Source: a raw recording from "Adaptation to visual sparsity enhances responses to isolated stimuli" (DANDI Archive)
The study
The authors image genetically targeted neurons of the motion-vision pathways in the optic lobe of living, head-fixed fruit flies by two-photon microscopy while the fly views light and dark patterns. They ask whether and how responses depend on stimulus sparsity, that is, whether contrast changes are rare and isolated or dense. The optic lobe is built of repeating columns; neighbouring columns serve neighbouring points of the visual field.

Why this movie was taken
It is one of many recordings, not chosen for what it shows. Mi1 neurons (ON-pathway medulla cells) express GCaMP6f (brighter = more calcium; genotype listed as +;UASGC6f;R19F01) in a female, 2-7 days old. One optical plane. Top: fluorescence. Bottom: difference from each pixel's median in this clip (grey none, white brighter, black dimmer). First minute of 7 min: 0 to 59.69 s, 195 frames, 4 raw frames averaged each, at a stated 13 raw frames/s (the file also carries a conflicting rate of 3). Background subtracted, smoothed, fixed contrast. Stimulus identity and times, scale and orientation are not recorded. Speckle is photon noise; paired black and white edges may be tissue motion; faint stripes may be stray stimulus light. Bleaching was not corrected.

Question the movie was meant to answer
Does calcium in Mi1 neurons change during this minute, and if so when, where, and how similarly across the field?

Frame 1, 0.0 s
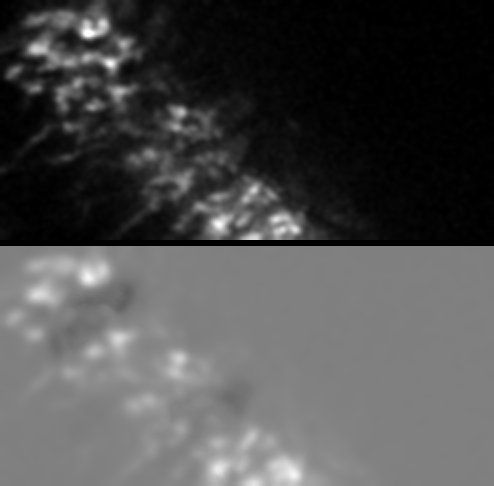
Mi1 neurons are columnar cells of the medulla, one per column, so the population forms a map of visual space. From other work, brightening hyperpolarises L1 and so lifts its glutamatergic inhibition of Mi1; Mi1 then depolarises, calcium enters, and its cholinergic terminals help drive the motion-detecting T4 cells. The sign inversion is not one synapse alone: glutamate-gated chloride channels and GABA receptors both shape Mi1's ON response (PMC6845231). GCaMP6f reports the calcium, slowed by the indicator. The experiment probes whether such responses depend on how rare or dense contrast changes are, though the stimulus in this clip is unknown.

The arbors form knotted, partly ring-like clusters along an oblique band of neuropil, with thin neurites running off one side. These clusters are probably branches in one or more medulla layers, cut obliquely, but the plane cannot assign each one to a single cell or layer. Baseline brightness varies with expression and focus as well as calcium, so it does not rank activity.

Calcium appears uneven now: many arbors at both ends of the band, and some between, sit above their own median, while a few neighbouring patches lie below it. That mixture suggests columns in different states. Unbleached indicator could lift the first frame generally, but would not explain the dim patches; a slight tissue shift might.

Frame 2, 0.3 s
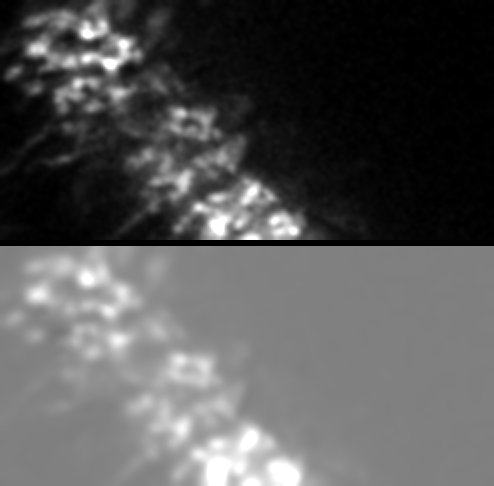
Calcium climbs in Mi1 arbors along much of the band within one 0.3 s frame, most strongly at the lower end and through the middle, where a partly ring-like cluster now stands out clearly above its median. The patches that had been below median, on one flank of the upper cluster and along the edge of the mid-band, have also risen. Bleaching can only lower signal, so it cannot explain this.

The change is not uniform: several small arbors on the opposite flank of the upper cluster, and part of its brightest arbor, fade slightly. Neighbouring columns therefore probably differ in timing, as expected if brightening reached different points of visual space at different moments. A release from L1 inhibition would fit, and GCaMP6f can rise this quickly, but without stimulus times this is a guess. The arbors mostly keep their positions, which argues against large sideways motion; a small focus shift could still contribute.

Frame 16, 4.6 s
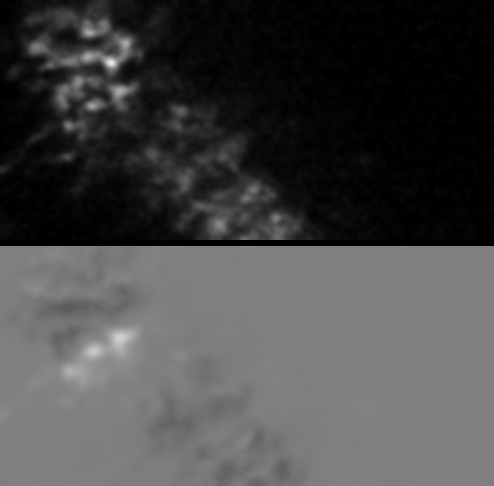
Mi1 calcium falls across most of the band, rebounds almost everywhere at 3.7 to 4.0 s, then drops again by 4.6 s, leaving much of the mid-band and lower end 20 to 30% below median. The rebound rules out bleaching as the sole cause of the first decline. Such a shared rise and fall would suit a luminance change covering many columns: brightening would relieve L1's glutamatergic inhibition, and dimming would restore it and pull tonic calcium down. Another fly of the study shows the same rise at 3.7 to 4.0 s of its own recording, followed by the same fall, so a programmed stimulus is a much likelier cause than tissue movement in this animal.

One short row of arbors at the inner edge of the upper cluster follows its own course. It gains calcium by 1.2 to 1.8 s while the lower end is fading, climbs again with the shared rise, and is still about 90% above median at 4.6 s, though reduced. A thin neurite beside it follows the same course, so these arbors may belong to one cell or a few adjacent columns seeing a local brightening.

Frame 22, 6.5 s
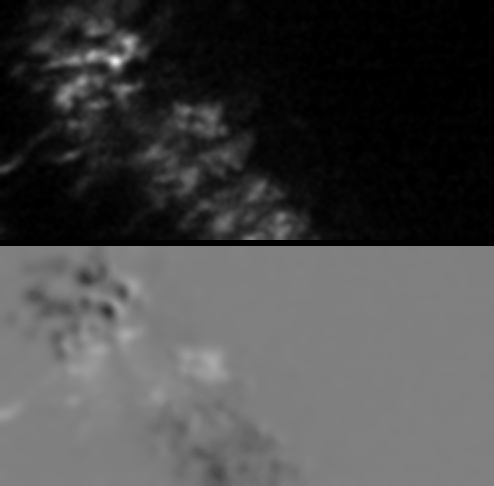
Calcium activity moves from one small group of Mi1 arbors to another. The row at the inner edge of the upper cluster fades gradually over nearly 2 s. That is slower than GCaMP6f alone would usually decay, so calcium itself probably falls slowly, perhaps because the drive is tapering.

Meanwhile, a compact ring-like patch at the near end of the mid-band dips to about 40% below median at 5.2 s, begins to recover at 5.5 s, and is above its median from 5.8 s onward. The adjoining mid-band and lower arbors stay below theirs. This confinement suggests one or a few columns were released from L1 inhibition by a local brightening, while their neighbours saw none or saw dimming. The two groups responding in turn could reflect a moving edge or separate local events; two sites cannot decide.

The rest of the upper cluster sinks further until about 5.8 s. At 6.5 s its arbors are smeared and have paired edges, so tissue motion makes changes there unreliable, but the patch rose before this.

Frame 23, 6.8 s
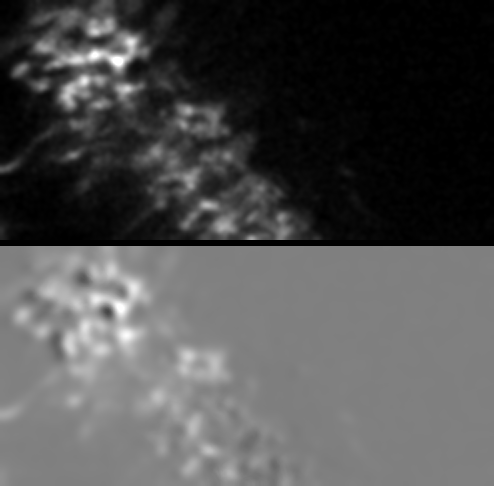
Mi1 calcium jumps across most of the band within one frame, and the upper part leads. The upper cluster goes from about 20% below median to 40% above it, the row at its inner edge from about 40 to 165% above, and the ring-like patch from about 40 to 95% above. The lower end starts as low but rises only to about its median. A brightening that relieves L1's inhibition across many columns, reaching those at the upper end slightly earlier, could do this, and GCaMP6f is fast enough.

Another Mi1 fly of the study jumps in the same frame of its own recording and also leads at the upper end. That favours a programmed stimulus over movement in this fly as the main cause.

The tissue did move: it lies slightly to one side at 6.5 s and remains there now, which leaves the same dark spots beside bright edges in the upper cluster and makes its finest differences unreliable. Sideways motion would only redistribute light, however, and nearly all the tissue gains. Fine branch detail is not sharper than before, so a large refocusing is unlikely, though a small depth shift cannot be excluded.

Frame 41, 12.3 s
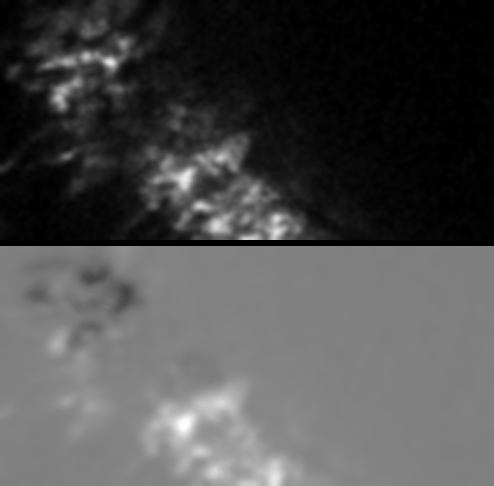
Mi1 calcium completes its shared rise and then separates along the band. At 7.1 s the lower end catches up abruptly, reaching more than twice its median, and the whole field peaks at nearly twice its usual level. The excess largely fades by 8.3 s, as if most columns' drive had been brief.

The mid-band then takes its own course. Its outer edge climbs to about 2.5 times median by 8.9 s and holds most of that; the inner cluster starts near 9 s and builds to about twice median by 12.3 s, the same branches brightening in place. GCaMP6f rises much faster, so its kinetics cannot set this pace. Lasting or repeated local release from L1 inhibition could, since in other work Mi1 holds a plateau during a 5 s brightening (PMC6845231). The lower arbors do not build: they stay roughly 40 to 60% above median.

The upper cluster is mixed by 8.6 s and largely below median at 12.3 s. The ring-like patch also fades, unevenly, to about its median beside strongly active arbors, and that sharp border favours different drive to neighbouring columns. The tissue lies displaced sideways near 8 to 9 s, so the fine paired edges then are unreliable; bleaching cannot explain the mid-band rise.

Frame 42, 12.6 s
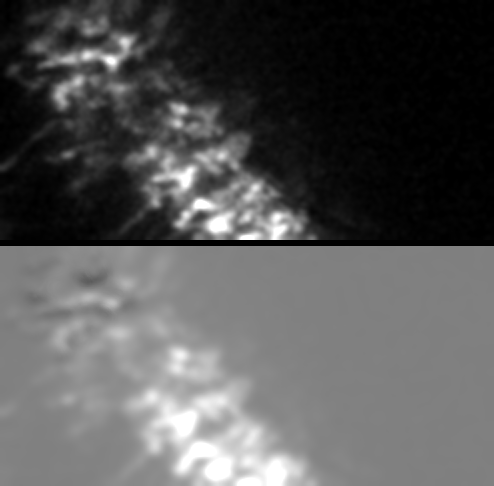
Mi1 calcium steps up across the mid-band and lower end within this one 0.3 s frame, on top of the mid-band's slow build-up. The strongest evidence is at the lower end, where branches already distinct at 12.3 s go from about 60 to 155% above median without changing shape or place. GCaMP6f can rise this fast, so a brightening shared by many columns, releasing them together from L1 inhibition, would fit.

The gain weakens toward the upper cluster, which moves from mostly below median to a mix of modest gains and remaining dim patches. At 6.8 s the upper end led instead. A bright pattern that reached these columns from one side then and from the other side now could explain both. Another fly of the study rises at the same moment, also from the lower end, which points to the stimulus rather than to tissue movement.

The ring-like patch jumps from about its median to more than twice that. Its fine structure does not sharpen measurably and the arbors hold position, so real calcium entry is the best reading for it too.

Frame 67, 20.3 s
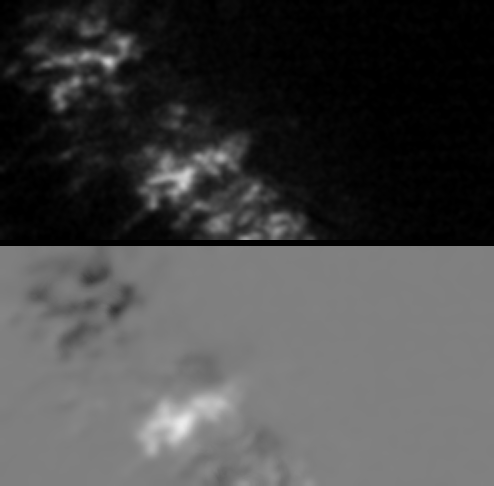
Mi1 calcium separates into a short-lived response at the lower end and a sustained one in the mid-band. The upper cluster catches up at 12.9 s, just as the lower end passes its peak. The lower arbors lose most of that peak by 13.8 s, recover a little near 15 s, drift toward median and end slightly below it, whereas the adjoining mid-band cluster, with its thin neurite, stays about twice to three times its median throughout. Both groups remain sharp and in place, so focus or bleaching cannot easily explain the split. The ring-like patch, on the cluster's other side, falls unevenly and ends about 30% below median, which supports column-specific drive.

A plateau of about 8 s far outlasts GCaMP6f decay, so calcium entry probably continues there. Lasting or repeated local brightening could keep one or a few columns released from L1 inhibition; spontaneous activity is also possible.

On top of this, nearly all arbors brighten at 19.1 s, the upper cluster first; the lower end peaks at 19.4 s. By 20.3 s they have dimmed again, leaving the upper cluster below median and the mid-band cluster reduced. Another Mi1 fly peaks at the same time, so this swing probably follows the stimulus rather than a depth shift.

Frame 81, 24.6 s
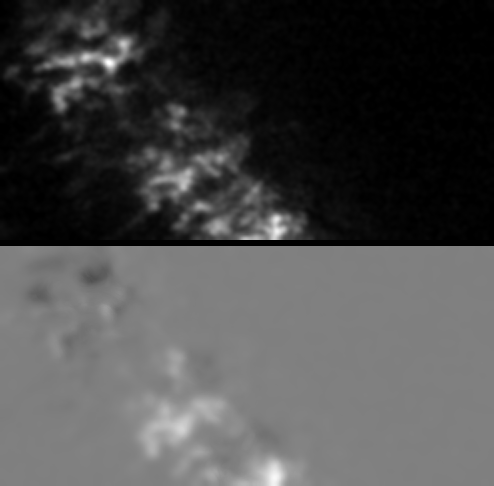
Three groups of Mi1 arbors now follow different calcium time courses. The main branch of the upper cluster climbs from its low at 21.2 s to a clear peak at 23.1 s, then is back near median by 24.0 s. The mid-band cluster stays well above median but dips at 22.2 s and recovers only by 23.7 s, after that peak, and two patches beside the main branch stay below median. A shared luminance step or uniform focus shift would not produce this, so a local release from L1 inhibition, or spontaneous activity, is more likely.

A small group at the lower end builds from about 21.8 s, dips slightly near 23.1 s, and is strongest at 24.6 s, when nearby lower arbors also rise. By then the mid-band has slipped again but remains about 80% above median, as if its sustained drive were tapering.

One side of the ring-like patch crosses above median by 24.0 s while the other stays slightly below. The patch may therefore contain branches of more than one cell, although slight movement could contribute to so fine a split.

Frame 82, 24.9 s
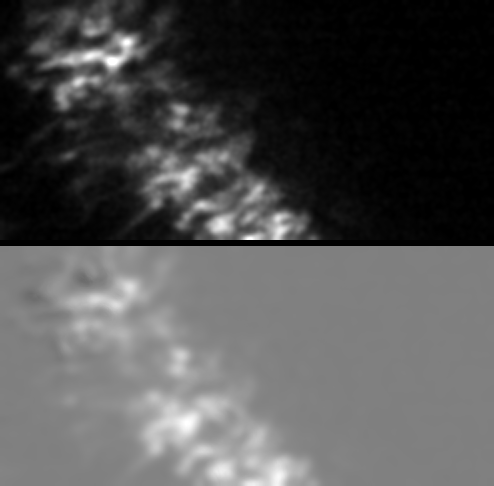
Mi1 arbors along nearly the whole band brighten together within one 0.3 s frame, so the separate time courses of the last few seconds are now overlaid by a shared rise. The main branch of the upper cluster goes from near median to about 40% above it, the ring-like patch gains, and many lower arbors rise sharply. The far branches of the upper cluster only regain their median, so the lower end leads, as at 12.6 s. The small lower group that was already strongest gains little and its peak even dims, so the rise is not a uniform scaling.

Shared jumps came at 0.3, 3.7, 6.8, 12.6 and 19.1 s, the last three about 6 s apart. Another Mi1 fly of the study jumps at these same times in its own recording, and at this one. Two brains would not move or fire spontaneously in step, so the stimulus almost certainly sets the timing; a bright pattern that relieves L1's inhibition in many columns is a good candidate. The leading end has changed from jump to jump since 6.8 s, which would suit a pattern arriving from alternating sides. The neurite below the mid-band and faint processes gain too, probably because they carry calcium from the same cells.

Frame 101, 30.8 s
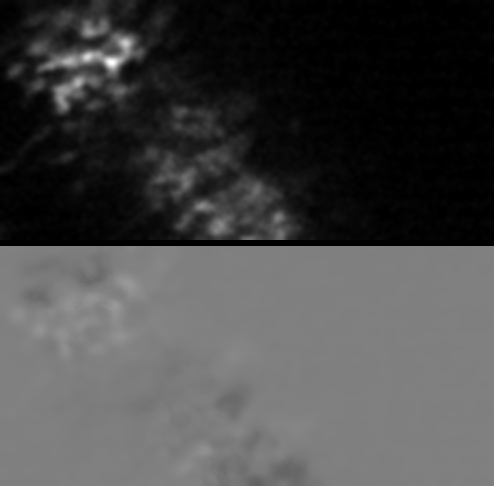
Mi1 calcium drops quickly after the shared peak, then the band settles into its quietest state so far. The upper cluster peaks one frame later than the lower end, at 25.2 s. By 25.8 s the ring-like patch and many lower arbors have gone from bright to below median, while the upper cluster's branch nearest the mid-band is still nearly 40% above. GCaMP6f can decay within this 0.9 s, so the extra calcium entry probably stopped soon after 24.9 s at the lower end and slightly later at the upper, as if L1's inhibition returned in turn. The tissue slides sideways around 25.5 to 26.2 s, which explains the paired edges in the upper cluster but not a loss over the whole lower band.

Recovery is uneven. The mid-band cluster remains above median at 25.8 s, fades by 27.7 s and rises weakly near 29 s, while neighbouring lower arbors stay below theirs. The lower arbors nearest the mid-band then regain some signal by 29.8 s as the mid-band falls again, which suggests small, separate changes in drive.

At 30.8 s most arbors lie near median, with weak gains in the upper cluster.

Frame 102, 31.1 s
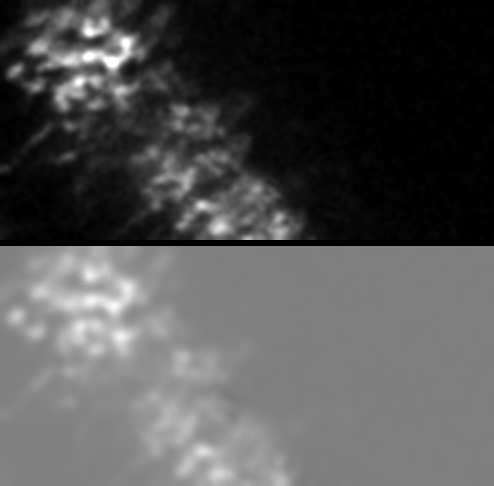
Mi1 arbors brighten together along the whole band within one 0.3 s frame, another shared rise. Since 6.8 s these have come at 12.6, 19.1, 24.9 and 31.1 s, 5.8 to 6.5 s apart if the stated frame rate is right. Another Mi1 fly of the study rises at the same moments in its own recording, so neither independent spontaneous activity nor tissue movement can easily set the time. A repeating brightening that relieves L1's inhibition across many columns is a good candidate.

The upper cluster gains most, including its two patches that were below median at 30.8 s, and it leads: the row at its inner edge is already more than twice its median, while the outermost lower arbors are only about 30% above theirs. At 12.6 and 24.9 s the lower end led instead, so the bright pattern may reach the columns from alternating sides. A small patch at the outer edge of the mid-band only returns to about median.

Every part of the tissue gains, the arbors stay in place without paired edges, and their fine structure does not sharpen measurably. That argues against sideways motion and against a large refocusing, so most of the rise is probably calcium.

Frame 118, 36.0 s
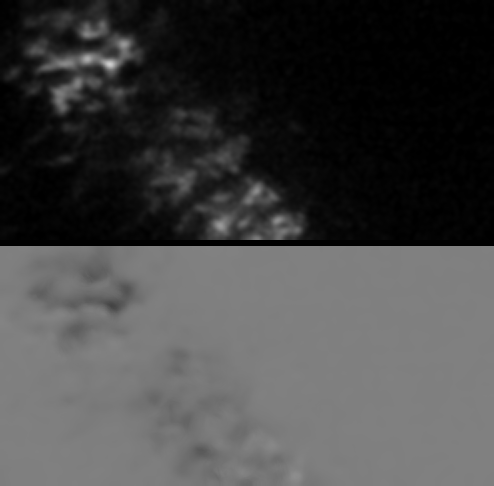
Mi1 calcium falls back quickly after the shared peak, which lasts two frames: the lower end is strongest at 31.4 s, when the upper cluster is already declining. Most of the excess along the band is gone by 32.0 s, much as it went after 24.9 s. GCaMP6f can clear this fast, so the shared drive was probably brief, with L1's inhibition then returning across many columns.

Two places depart from this pattern. The small patch at the outer edge of the mid-band, which only reached about median at the first peak, is among the most depressed regions at 32.0 s, together with the adjacent side of the ring-like patch, suggesting that these columns saw local dimming. By 33.5 s arbors at the outermost lower end are clearly above median while the mid-band lies below. They stay so until 34.5 s and are near median by 35.1 s, so this is probably a local response in one or a few columns.

Paired edges in the upper cluster at 32.6 s show tissue motion, so its small fluctuations are unreliable. By 36.0 s that cluster and much of the mid-band are 20 to 30% below median, a low state again about 5 s after a shared rise.

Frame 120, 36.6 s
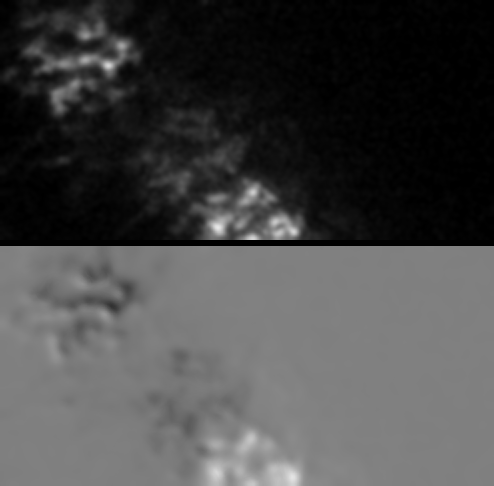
Calcium rises steeply in Mi1 arbors at the lower end while the adjoining mid-band stays depressed, so neighbouring parts of the map are in opposite states. The increase takes two steps: the branches nearest the mid-band lead at 36.3 s, and the outermost ones gain most by 36.6 s, ending about 60% above median. That order could mean a brightening spreading across adjacent columns, but two frames cannot establish a direction.

The same lower branches brighten almost in place, which suggests real calcium entry, probably as L1's inhibition lifts over several columns. The mid-band dips further at 36.3 s, most at its outer edge, and has partly recovered by 36.6 s; a brief local darkening could do this, but the change is small. Paired edges in the upper cluster show slight sideways movement, too small to account for the lower end's gain.

Another Mi1 fly of the study also begins to brighten at its lower end at 36.6 s, so this onset probably follows the stimulus. It is not a band-wide jump like the earlier ones: the upper cluster remains 20 to 35% below median.

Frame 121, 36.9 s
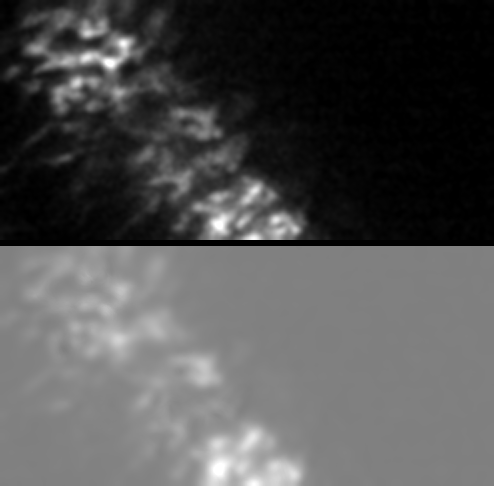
Mi1 arbors brighten together along nearly the whole band within one 0.3 s frame, another shared rise, 5.8 s after the last. Another Mi1 fly of the study rises at this same moment, so a stimulus that relieves L1's inhibition over many columns remains the best explanation.

The lower arbors began rising at least 0.6 s earlier and now reach about 90% above median, while the upper cluster climbs from nearly 30% below to about 35% above. The lower end therefore leads, as at 12.6 and 24.9 s and unlike at 31.1 s. Its early gain may be the front of the same event crossing the map rather than a separate local response; both are possible. The ring-like patch jumps from about 35% below median to 90% above it, and a diffuse patch between it and the upper cluster more than triples. That patch has risen in every earlier shared event while doing little between them, so it probably holds branches driven mainly by such events.

The upper cluster loses its paired edges as the tissue returns to its usual place, but fine structure does not sharpen measurably, so refocusing is unlikely to explain much of the gain.

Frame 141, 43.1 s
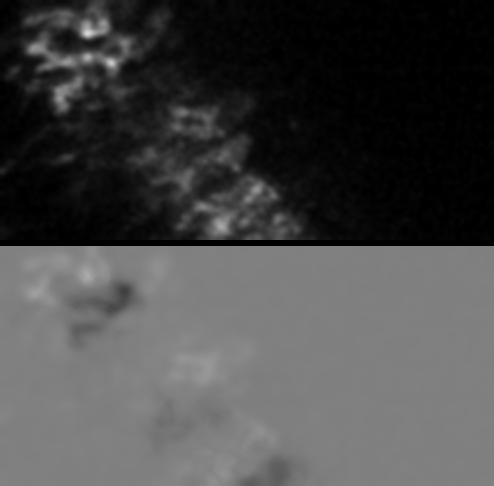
Mi1 calcium drops steeply after the shared peak, and local differences take over again. The far branches of the upper cluster peak last, at 37.2 s. The lower arbors fall from their strongest signal to slightly below median by 37.8 s while still sharp and in place, so falling calcium explains this better than defocus, probably as L1's inhibition returned.

The ring-like patch outlasts that decline: it is still about 40% above median at 37.8 s, below it by 39.1 s, and above again by 42.2 to 43.1 s. A uniform focus shift would not spare one patch, so its column or columns probably received longer drive. The outermost lower arbors rise briefly at 39.1 s, then sit increasingly below median from 40.0 s, by about half at 42.8 s, perhaps because local brightening gave way to dimming. Their inner neighbours brighten briefly around 41.5 s instead.

The upper cluster also divides. Its branch nearest the mid-band falls to about 40 to 50% below median at 41.8 s and again at 43.1 s, while the far branches sit 10 to 25% above. The tissue is displaced very little then, so these are probably real, opposite calcium changes in neighbouring columns.

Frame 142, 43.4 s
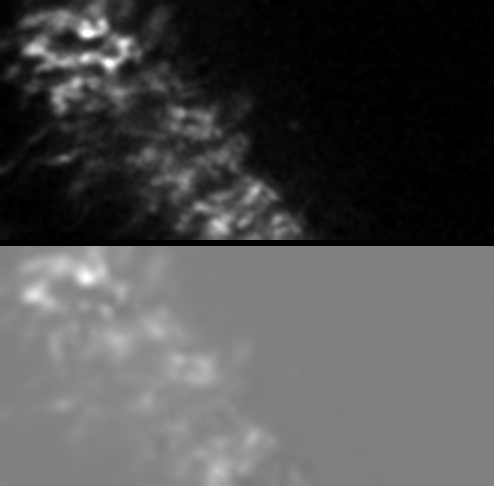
Mi1 arbors brighten together along nearly the whole band within one 0.3 s frame, another shared rise, 6.5 s after the last. Another Mi1 fly of the study rises at this moment too, which periodic tissue movement could not explain; a repeating brightening that relieves L1's inhibition across many columns remains a good candidate.

The upper cluster leads, as at 31.1 s and unlike at 36.9 s. Its far branches reach about twice their median and its depressed branch rises to around 20% above, while the outermost lower arbors only return to about theirs. The alternation of the leading end fits a bright pattern reaching these columns from one side and then the other. The ring-like patch, already above median, gains about 50% more, as much as the mid-band does from below its own.

The diffuse patch between the upper cluster and the ring-like patch reappears, as at 36.9 s, with thin neurites beside the band. The tissue shifts very little and its fine structure does not sharpen measurably, so these are probably branches of the same cells responding to the shared event, although a small depth shift cannot be excluded.

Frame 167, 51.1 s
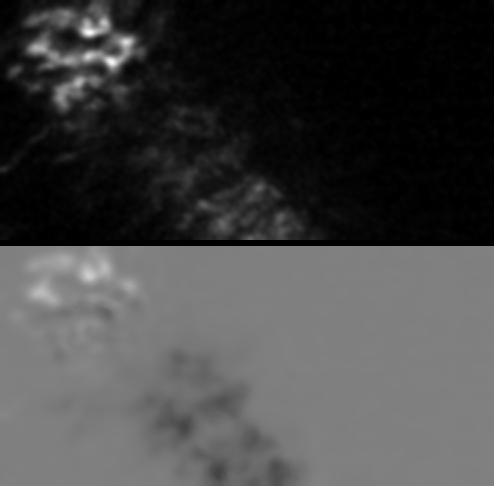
Mi1 calcium passes through a low state and then another shared rise. After the lower end's late peak at 43.7 s the signal falls: by 45.2 s the upper cluster's branch nearest the mid-band is almost 60% below median, while some lower arbors remain near median until about 44.6 s. That branch recovers slowly through 48.6 s, when the ring-like patch brightens to 40% above median beside a depressed mid-band. That confinement suggests a local release from L1 inhibition in one or a few columns.

At 49.2 s nearly all arbors brighten together, including the mid-band, 5.8 s after the last shared rise. The lower end and ring-like patch are strongest in that frame; at 49.5 s they already fade while the upper cluster goes on to its peak. The lower end therefore leads again. Another Mi1 fly of the study rises at the same time and in the same order, so a bright pattern crossing the map is likely.

By 49.8 s only the upper cluster is strongly active. At 51.1 s its far branches are still 50 to 60% above median, while the mid-band and lower arbors are 40 to 60% below. The arbors lie close to their usual places, so this probably reflects different drive across columns.

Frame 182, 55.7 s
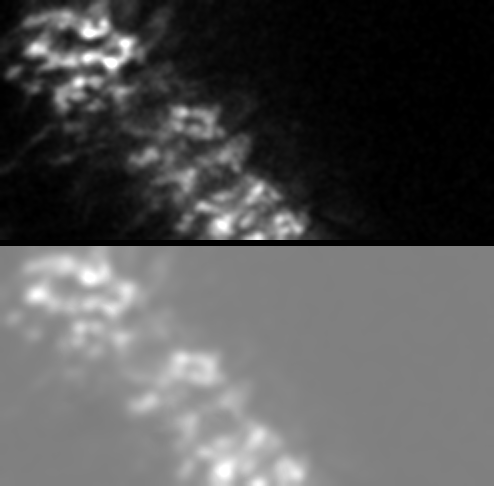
Mi1 calcium first rises locally, one patch after another, and then across the band. Two to three branches on the far side of the upper cluster stay 60% or more above median throughout, far longer than GCaMP6f decay, so their drive probably continues. The inner branch peaks near 52.6 s and is below median by 54.8 s. A small patch at the outer edge of the mid-band brightens by 53.5 s, then the adjacent ring-like patch does by 54.2 to 54.8 s as the first fades. This sequence toward the upper cluster could reflect a moving bright edge releasing successive columns from L1 inhibition, or separate local events.

A shared rise then begins at 55.4 s in the upper cluster and ring-like patch, while the lower end is still near median. By 55.7 s, about 6 s after the last shared peak, nearly all arbors are strongly active and the lower end has roughly doubled. Its branches brighten greatly in place, which favours real calcium entry. The upper end leads this time, after the lower end led at 49.2 s, and another Mi1 fly of the study shows the same time and order. A bright pattern reaching the map from alternating sides would fit; the diffuse patch and neurites rise with it.

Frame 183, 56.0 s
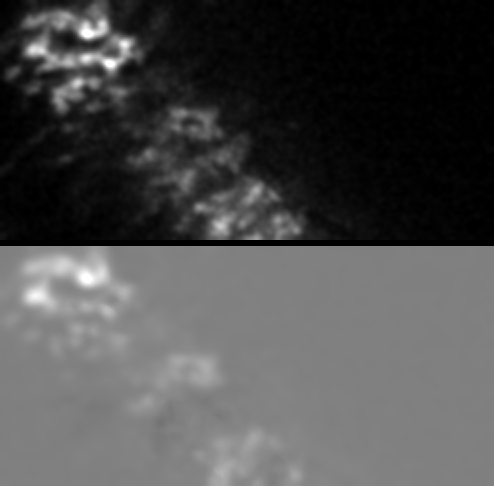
The shared rise collapses across most Mi1 arbors, leaving mainly the activity that preceded it. Within one 0.3 s frame the mid-band branches fall from about 50% above median to about or slightly below it, and the lower arbors lose about three quarters of their gain above median. The far branches of the upper cluster, already active before the peak, stay about twice their median, and the ring-like patch, also active beforehand, remains about 65% above. Sustained local release from L1 inhibition therefore probably underlies a brief shared event.

The speed is informative. About 60% of the field's excess over the level that preceded the peak is gone in 0.3 s, which is close to what GCaMP6f can follow once calcium entry stops, so the drive probably ended at or just before 55.7 s. The diffuse patch and thin neurites fade with the arbors, which stay mostly in place and no less sharp. Ordinary calcium clearance, as L1's inhibition returns, is therefore a sufficient explanation for most of the fall.

